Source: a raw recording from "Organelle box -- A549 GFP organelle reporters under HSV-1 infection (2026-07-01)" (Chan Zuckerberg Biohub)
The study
Live A549 human lung adenocarcinoma cells, each well carrying one GFP-tagged organelle marker, are left uninfected or given mCherry-tagged herpes simplex virus 1 (HSV-1) at MOI 3, and imaged on a spinning-disk confocal.

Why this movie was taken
It is one of 16 fields from infected well B5; 9 uninfected fields of the same marker come from well A5. Nobody chose it for what it shows, and it may be uneventful. Four panels of one field: top left, GFP-tagged G3BP1 (a marker for stress granules), maximum projection that may not span the cells' whole depth; top right, label-free phase, one plane; bottom left, the virus's mCherry, which fills infected cells, one plane; bottom right, Hoechst (DNA), one plane. Seven frames at 0, 3, 6, 9, 12, 15 and 18 h after virus was added; 0.351 µm per pixel. Contrast is fixed, gamma 0.7; the brightest parts can saturate. Bleaching, drift and focus are uncorrected. Cells can move, divide or detach unseen between frames. Fields of one well may overlap and are not independent replicates.

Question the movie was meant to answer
No specific question is stated. Do the G3BP1 signal, viral mCherry, nuclei or cell shape change over 18 h after virus addition and, if so, when and in which cells?

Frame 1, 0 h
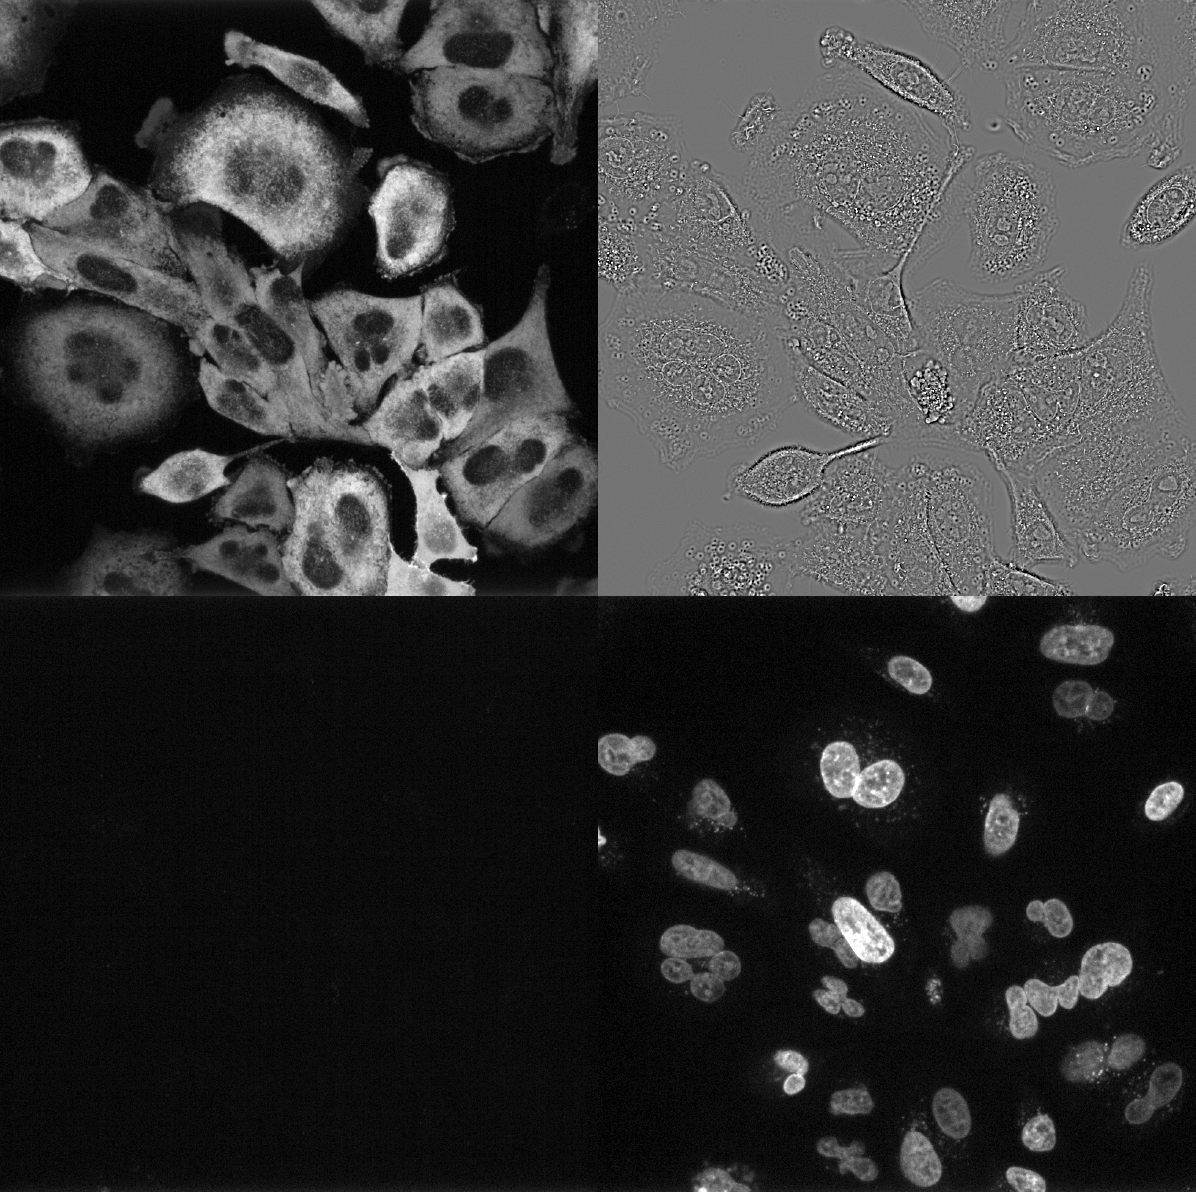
These A549 lung carcinoma cells carry GFP-tagged G3BP1, an RNA-binding protein that is normally dispersed through the cytosol. In other work, when eIF2α phosphorylation stalls translation, mRNAs released from polysomes bind G3BP1 and condense with it into stress granules. HSV-1 makes double-stranded RNA that can activate the eIF2α kinase PKR, but its ICP34.5 and Us11 proteins oppose that shutdown and its vhs nuclease degrades mRNA. The experiment can therefore show whether infected cells form granules or keep G3BP1 dispersed as the virus expresses its genes, replicates DNA in the nucleus and remodels the cell.

At 0 h the cells look unstressed by this measure: G3BP1 fills the cytoplasm, is depleted from nuclei and forms no clear granules. Its level varies between cells, and one spindle-shaped cell with a Hoechst-stained nucleus shows almost none, so it cannot report granules. Viral mCherry is absent, as expected before viral genes are expressed. Most cells are flat and spread. Many have lobed or multiple nuclei, probably from earlier failed divisions; this predates infection and must not later be read as viral damage. Faint Hoechst specks around some nuclei may be mitochondrial DNA or dye in lysosomes. One shrunken, granular body with fragmented DNA is probably already dead.

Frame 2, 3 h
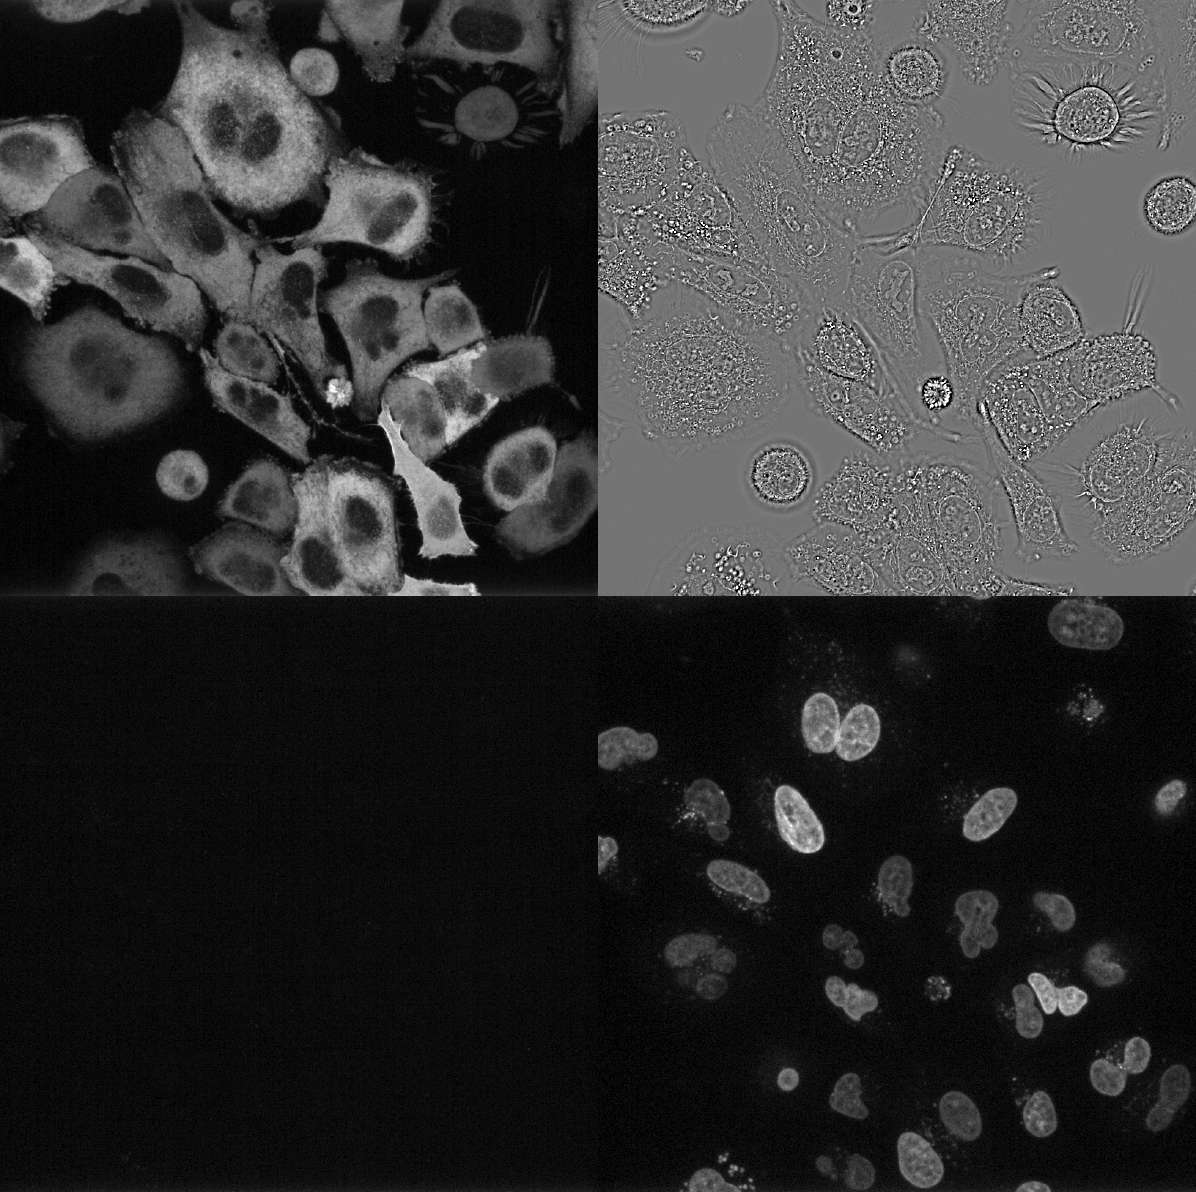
Several cells loosen their grip and contract, while G3BP1 stays dispersed without clear granules. The two spindle-shaped G3BP1-expressing cells and the G3BP1-poor cell are now round. Near the upper right, a spread cell has become a ball ringed by retraction fibres, still tethered to old adhesion sites. Other cells shrink only partly, and many remain spread or migrate, so G3BP1-expressing cells still cover about 60% of the field, down from 65%.

The rounding probably has more than one cause. Uninfected fields of this marker also contain round cells with metaphase plates, and the fibre-ringed cell fits mitosis: a cluster of Hoechst grains replaces its two-lobed nucleus and G3BP1 fills it evenly, as expected once the nuclear envelope opens, although no plate is resolved in this plane. Infection, handling stress or ordinary detachment could explain the others; in HeLa cells, HSV-1 cytopathic change was reported only from 8 to 10 h (PMC6249643). Viral mCherry is still undetectable, so the rounded cells cannot be identified as infected. The bright compact body matches the earlier dead cell, so it is not a stress granule.

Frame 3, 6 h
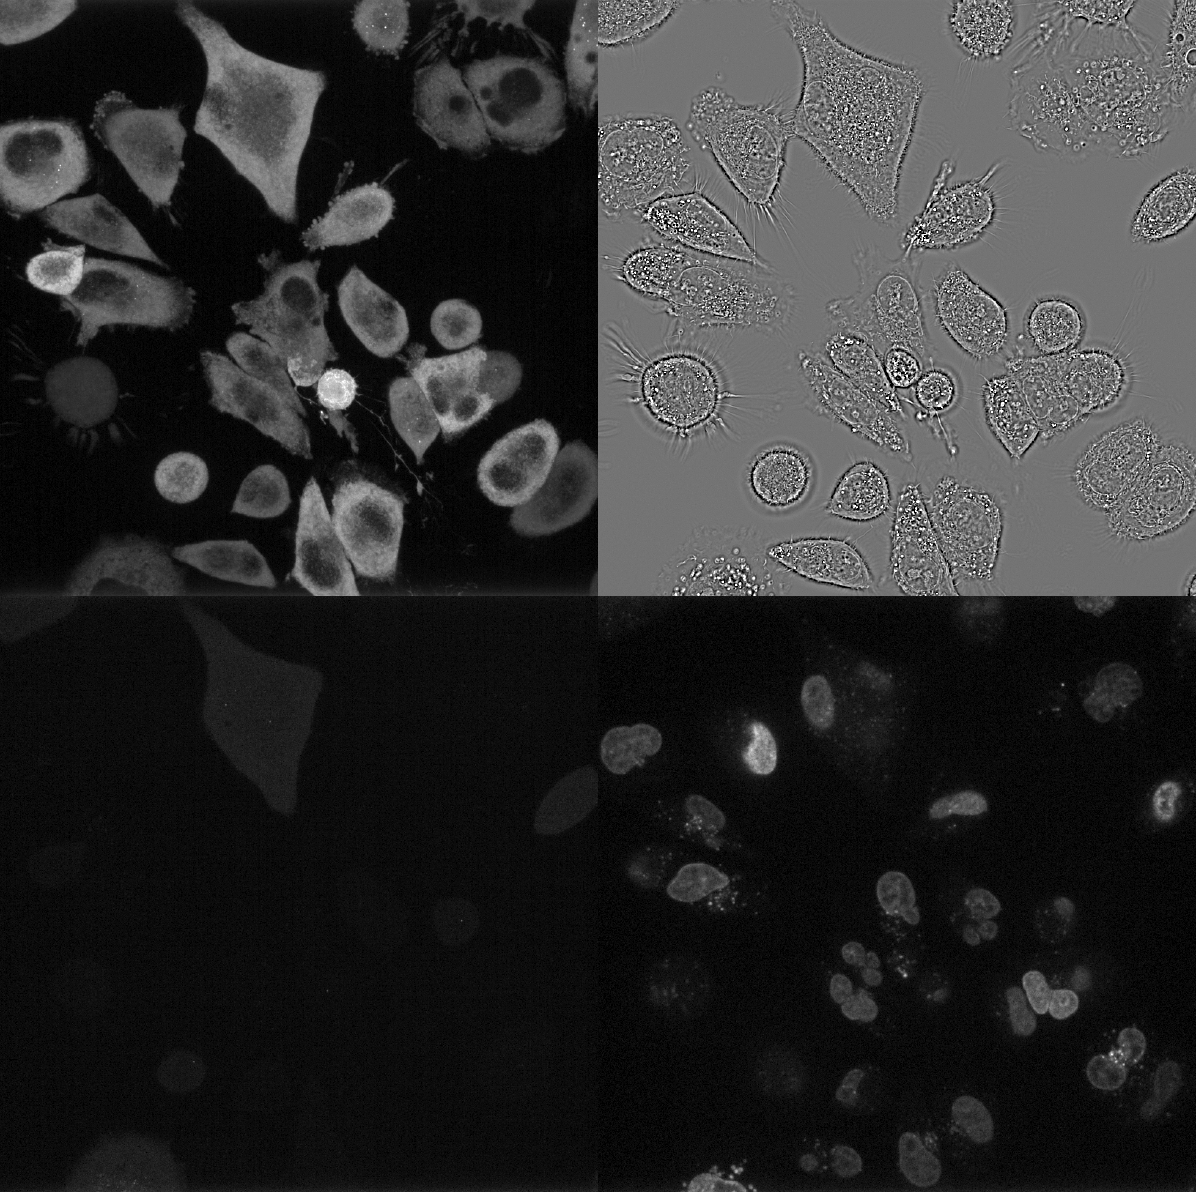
Viral gene expression has become detectable, in some cells before others. Weak mCherry fills the large polygonal cell near the top, the G3BP1-poor cell at the right edge, a broad flat cell at the lower-left edge and several rounded cells. The G3BP1-poor cell rules out GFP bleed-through as a general explanation. One mCherry-positive ball was already round at 3 h, but the flat positive cell has not rounded and the G3BP1-poor cell has elongated again, so rounding and reporter onset are only loosely coupled.

Contraction now affects most cells: G3BP1-expressing cells cover 42% of the field instead of 60%, whereas cover rises in three uninfected fields over the same interval. Infection is therefore the likely driver, perhaps through weakened adhesion with continued actomyosin pull, before the reporter is clear in many cells. Some rounding looks mitotic instead. The four-nucleated cell at left is now a fibre-tethered ball with even G3BP1 and only faint Hoechst streaks. The fibre-ringed ball at upper right is replaced by two abutting cell bodies, only one with a clear nucleus, suggesting an unequal division.

G3BP1 remains mostly dispersed, with a few tiny puncta in some cells. The G3BP1-poor cell's nucleus has a bright rim and darker centre, possibly chromatin displaced by viral replication compartments, though one plane cannot establish this.

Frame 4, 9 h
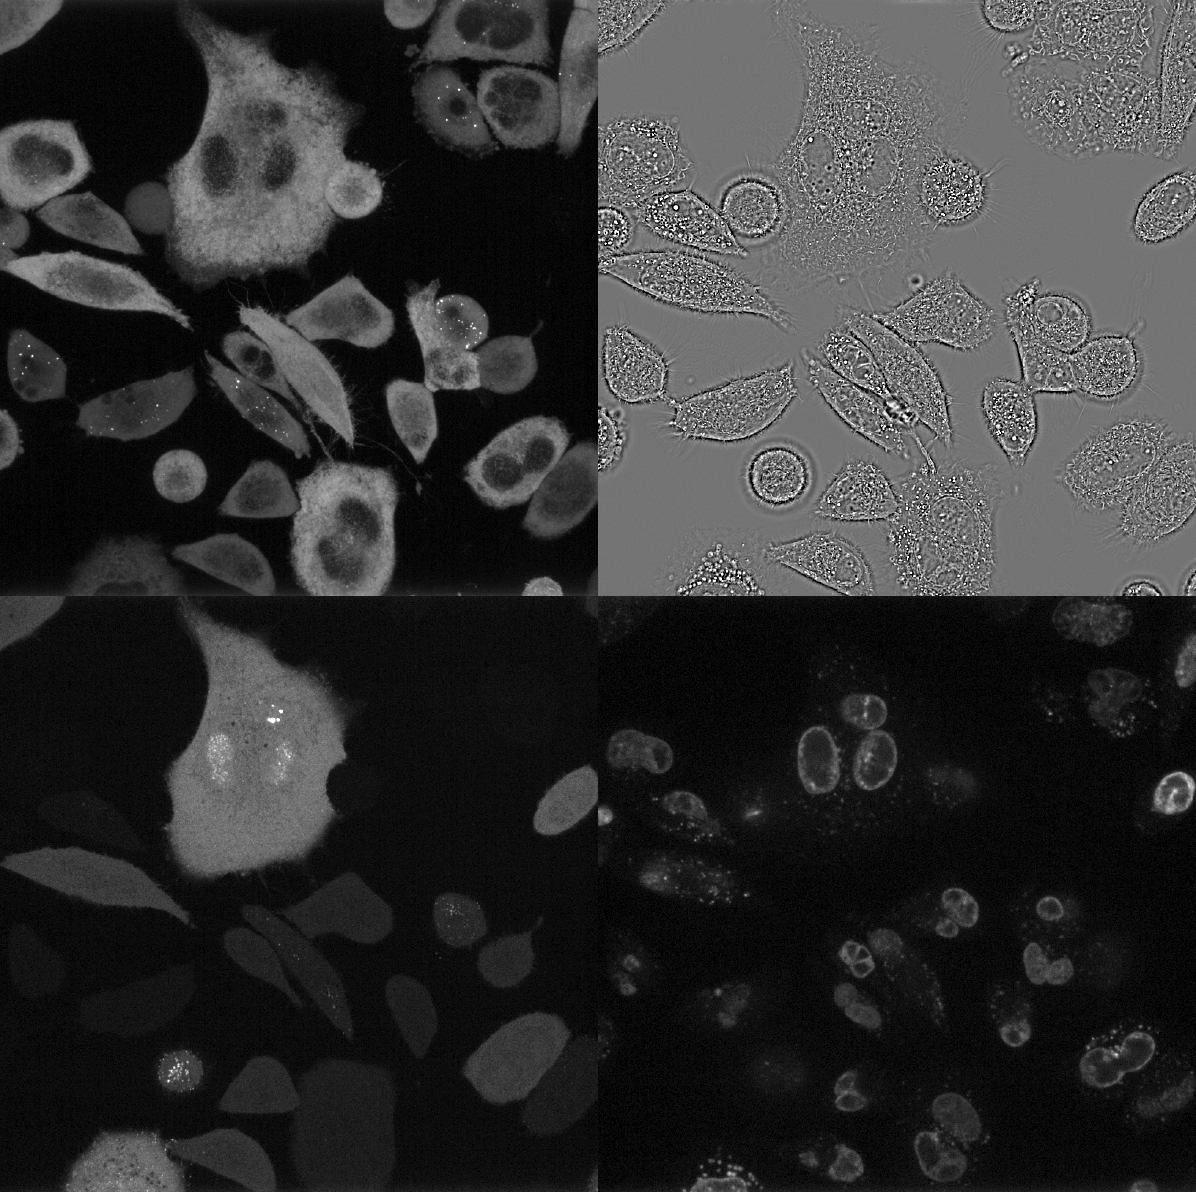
Infection has moved well into its productive phase in some cells. The large polygonal cell has raised its mCherry steeply, and its three nuclei, of which only two were evident at 0 and 3 h, now contain mCherry puncta, while Hoechst-stained DNA forms a rim around darker interiors. The right-edge cell and the binucleate cell at lower right also show marginated DNA. This strengthens the case for viral replication compartments displacing chromatin, as described in other HSV-1-infected cells (PMC6832731). If the reporter is fused to a structural protein, the puncta could be capsid assembly sites, but the tag is not specified.

Several mCherry-poor or mCherry-negative cells now carry discrete G3BP1 puncta, whereas the polygonal cell keeps G3BP1 dispersed. Puncta are about twice as dense as at 6 h and far denser than in three uninfected fields, so small infection-associated stress granules are likely. Viral suppression of eIF2α signalling could explain their absence from the polygonal cell, but one moderately mCherry-positive round cell also has puncta, so the separation is not strict.

Division continues amid infection. The tethered ball at left is replaced by two weakly mCherry-positive daughters joined by a thin bridge, each with several small nuclei and puncta. Beside the polygonal cell, an mCherry-negative ball holds a short dense Hoechst bar, probably a metaphase plate.

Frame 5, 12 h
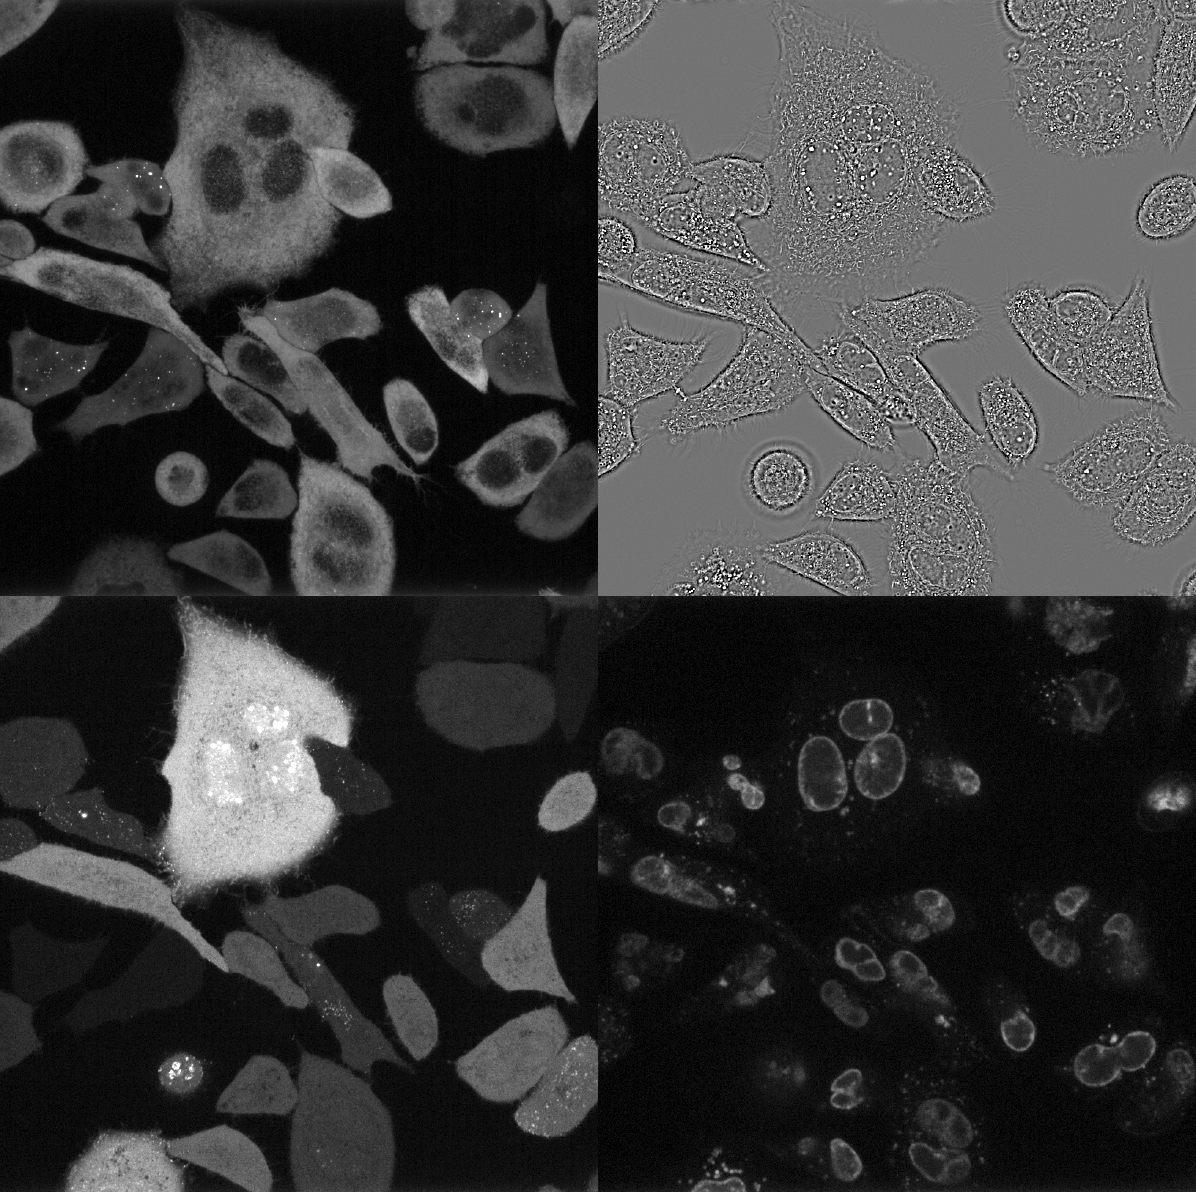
The polygonal cell is entering late infection: its mCherry has climbed steeply and its nuclear puncta have grown into large foci in all three nuclei. The nuclear interiors are nearly empty of Hoechst signal, with DNA mostly at the rims, as expected if replication compartments keep pushing chromatin outward. New mCherry specks along its edge could be virions leaving the cell, but only if the tag is on a virion protein.

Infection also broadens. The triangular cell at right and its lower-right neighbours brighten, and cells at upper left and upper right become clearly detectable. At MOI 3 these may be slow first infections; secondary spread is also possible.

G3BP1 stays dispersed in the brightest cell, but strong viral expression does not exclude granules: the triangular cell respreads, brightens about fivefold and gains roughly ten new puncta. Puncta persist in the two daughters at left and the round cell beside the triangular one. They disappear from an mCherry-negative spindle near the centre, so these probable granules are reversible.

Mitosis has gone wrong in places. The cell that held the Hoechst bar has flattened beside the polygonal cell, still mCherry-negative, with puncta and several small nuclei, as after faulty chromosome segregation. The two bodies at upper right are now one cell, as if they had re-merged.

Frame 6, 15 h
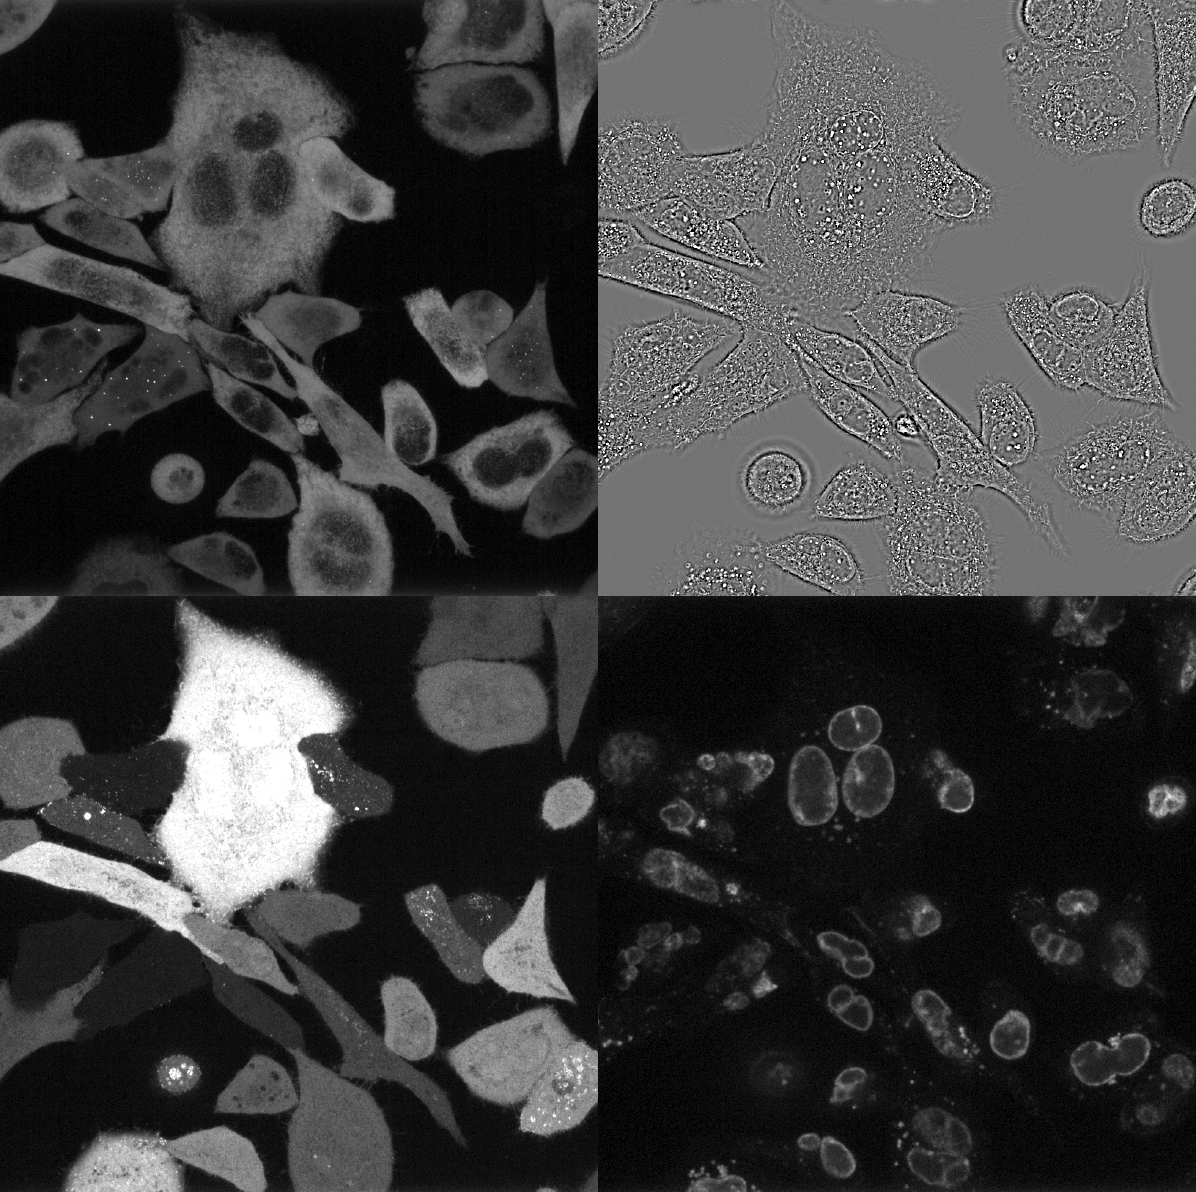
Viral protein expression keeps rising, but cells remain at very different stages. The polygonal cell now approaches saturation of the mCherry channel, so its nuclear foci can hardly be followed. Its DNA still lines the nuclear rims, and refractile vesicles have become more conspicuous around its nuclei, perhaps from late membrane remodelling or stress. It stays attached and intact. The left spindle cell and the right triangular cell brighten strongly, and a cell spreading in from the lower-left edge gains mCherry. By contrast, the two daughters at left barely brighten; in other work most infected cells that pass through mitosis became nonpermissive for HSV-1 gene expression (PMC5750403), which would fit.

The small cell against the polygonal cell's right flank carries more mCherry specks and its diffuse signal roughly doubles. This favours its own viral expression, though it may also take up virions or debris from its neighbour.

G3BP1 puncta persist in the two daughters, in the strongly infected triangular cell and beside the polygonal cell's left flank, where a boundary now divides the post-mitotic cell into two abutting bodies with faint mCherry. The round cell beside the triangular one has lost nearly all its puncta with little change in diffuse mCherry, so reporter level alone does not predict granule loss.

